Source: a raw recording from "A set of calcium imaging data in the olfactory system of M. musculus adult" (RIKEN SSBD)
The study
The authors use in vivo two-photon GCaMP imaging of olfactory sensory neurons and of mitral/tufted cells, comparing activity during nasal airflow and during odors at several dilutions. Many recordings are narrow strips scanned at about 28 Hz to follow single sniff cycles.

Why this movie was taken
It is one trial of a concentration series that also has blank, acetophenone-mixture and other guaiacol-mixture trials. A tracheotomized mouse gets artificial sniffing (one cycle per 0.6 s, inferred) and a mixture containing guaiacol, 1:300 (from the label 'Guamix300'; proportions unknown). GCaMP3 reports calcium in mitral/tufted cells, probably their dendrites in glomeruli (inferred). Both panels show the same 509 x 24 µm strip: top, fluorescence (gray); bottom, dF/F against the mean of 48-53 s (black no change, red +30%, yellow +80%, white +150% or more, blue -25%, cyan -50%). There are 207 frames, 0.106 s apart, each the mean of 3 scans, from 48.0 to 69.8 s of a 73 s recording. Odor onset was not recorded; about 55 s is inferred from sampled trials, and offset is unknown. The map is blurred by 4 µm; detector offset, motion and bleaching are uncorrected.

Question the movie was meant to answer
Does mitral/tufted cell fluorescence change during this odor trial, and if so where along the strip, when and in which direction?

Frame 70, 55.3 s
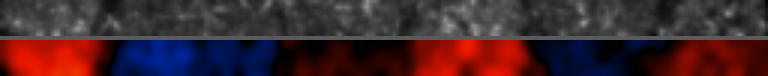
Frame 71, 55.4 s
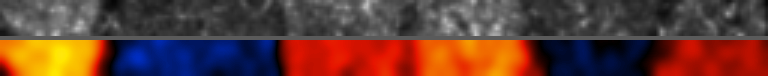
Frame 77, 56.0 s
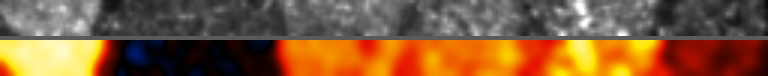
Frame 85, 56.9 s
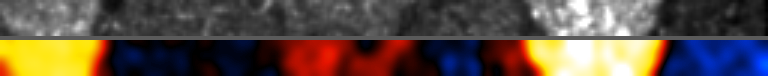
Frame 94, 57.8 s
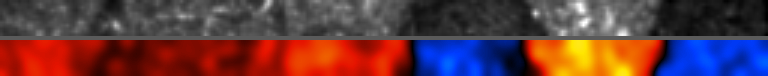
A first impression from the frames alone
Odor-excited glomeruli reverse to lasting calcium below baseline and lose their airflow rhythm. Frames: these three tufts rise at 55.3-55.4 s. They then cross baseline at separate times, the right end and right of centre by about 57 s and the left end near 59 s. They stay at about -24 to -32% without sniff ripple to the end, at least 8 s after the inferred odor offset. The blank trial keeps cycling, so bleaching or stopped airflow does not explain this. Established: slow GCaMP3 decay returns signal to baseline but not below it. Inference: odor desensitizes the sensory neurons so they stop responding to airflow, or inhibition outlasts the odor. If adaptation is the cause, odor and mechanical drive share a transduction step that one odor pulse can disable.

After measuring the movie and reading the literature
Brief odor silences airflow rhythm in some glomeruli
In one mouse, odor made several of six spots in the smell centre of the brain go dark and stop following the artificial sniffs, often for many seconds, while other spots kept following them; why is not known.

The cause could not be tested here; the event itself is solid. Before odor, the mitral/tufted signal of each glomerulus in this strip rises and falls with every artificial sniff (about 1.67 Hz). The first reader saw three glomeruli rise with odor, sink below baseline and stop following the sniffs. In the 1:300 trial they end at -24, -29 and -27%, below their usual troughs of -10 to -12%. Their rhythm over the last 8 s is under 2% of normal, at noise level, and a test ripple of one tenth was recovered from the same traces. Two neighbours keep cycling in the same frames, so airflow had not stopped. Landmarks do not shift, and dark blocks end at glomerular borders.

Rhythm is lost in 17 of 24 glomerulus-by-odor-trial pairs and in none of six in the blank. For the three named glomeruli it is 12 of 12, but only 9 of 12 stay quiet to the end. A further glomerulus behaves differently: it follows sniffs strongly during odor, loses its rhythm soon after the presumed offset near 61 s, and recovers over 5-7 s. Averaging, blur and colour scaling cannot produce this, since they treat cycling and silent blocks alike.

Two glomeruli recover sooner at weaker labelled dose: the left one at 62.6 and 65.0 s for 1:8100 and 1:900, not by 69.3 s at 1:300; the right end at 64.8 s only for 1:8100. Two other affected glomeruli show no such order, and there is one trial per dose, given in descending order.

Falling below baseline needs no special process if the baseline contains airflow-driven activity (inference). What removes that drive is open. Loss of sensory input is slightly favoured: rhythm disappears completely, and suppressed mitral/tufted signals usually accompany reduced glutamate input (PMC8059884). Several measurements oppose simple adaptation. Peak size does not predict silence (Spearman 0.21, p=0.32). One of the most excited glomeruli never falls silent. The fourth glomerulus at 1:8100 rises no more than in the blank (+22 versus +24%) yet stays silent 13 s. Receptor inhibition or bulb inhibition fits those cases better.

The record has no paper. The likely source, Iwata et al. 2017, was not readable, and its Figure 6/S6 may plot these traces. Suppression, habituation and sniff-locking are known. In the papers I opened I did not find complete loss of the airflow rhythm in odor-excited glomeruli for seconds after odor. All of this is one mouse and one strip. The decisive test is imaging sensory axons of the same glomeruli, or blocking GABA receptors, with dose order shuffled.

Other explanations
1. Long-lasting bulb inhibition, about 40%. FOR: G4 at 1:8100 silenced without extra excitation; peak size does not predict silence; strongly excited glomeruli share the strip; G2 falls at guaiacol onset while still rippling; inter-glomerular suppression is known (PMC11908152). AGAINST: ripple under 2% for 8-13 s; dose-ordered recovery of G1 and G6 although G5 peaks barely change (+139, +139, +147%). Not excluded.
2. Receptor antagonism or inverse agonism by lingering odor: a sub-case inside the 53%. FOR: G4 at 1:8100; antagonism is widespread (PMC7335155). AGAINST: G1, G4 and G6 are excited first at 1:300.
3. Airflow stopped or changed globally: under 2%. G2 and G5 ripple persists in the same frames. Local airflow changes inside the nose are not tested.
4. Focus, motion, bleaching: about 3%. Texture correlation does fall in silent blocks (0.77 in G4), but shift is at most 1 px, borders are sharp, neighbours intact, and G1 and G6 recover at 1:8100.
5. Averaging, blur, colour scaling or excerpting: under 1%. Three-scan averaging gives 9.4 frames/s, over 5 samples per sniff, applied equally to blocks that keep rippling; injected 10% ripple is recovered. The excerpt ends at 69.8 s, so final recovery is unseen. Offset changes the percentages, not loss of rhythm.
6. Slow GCaMP3 decay alone: about 1%; cannot take signal below the cyclic trough.

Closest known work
Nearest: PMC8059884 (opened): mitral/tufted calcium suppression usually accompanies reduced glutamate; authors offer sensory adaptation, receptor inhibition or loss of external tufted drive. What is left as new, in what I read: glomeruli first excited by odor losing the airflow rhythm completely, many of them for seconds after offset, with earlier recovery at weaker dose in two.
PMC7198493 (opened): OMP-knockout sensory neurons fire 1.7 s after a mechanical puff, are suppressed 4.7 s, then recover; wild type largely keeps firing. Same: seconds-long silencing of a cAMP/mechanical drive. Different: knockout sensory neurons, not odor silencing airflow rhythm in mitral/tufted glomeruli.
PMC4585128 (opened): after 30 s of odor, mitral/tufted glomerular odor responses are about 70% at 1 min and recover by 6 min, attributed to sensory neurons. Different: odor, not airflow, responses.
PMC11908152 (opened): dose-dependent inter-glomerular suppression; passages read do not treat airflow rhythm.
PMC7335155 (opened): sensory antagonism; no mechanical drive in passages read.
PMC7378796 (opened): sniff-locked activity, mechanosensation cited as its basis.
PMC3610170 (opened) and PMC4219419 (opened): habituating and slowly modulated odor responses.

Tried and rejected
Rejected as causes: stopped airflow (G2, G5 keep rippling), blank drift (0 of 6 blank blocks lose ripple), focus or motion, loss of ripple from dimming (ripple/F 0.05-0.10), display clipping, frozen frames, insufficient sensitivity (10% ripple injection recovered in the silent blocks).
Tested and not supported: strong excitation as the trigger (Spearman 0.21, p=0.32; G5 excited but never silent in 4 of 4); restriction to three glomeruli (G3 loses rhythm in 4 of 4 odor trials, G2 below 10% in 1 of 4); dose-ordered duration everywhere (2 of 4 affected glomeruli); permanence to movie end (9 of 12 pairs).
Not runnable: sensory-axon imaging, receptor block, shuffled dose order, repeat trials or mice.

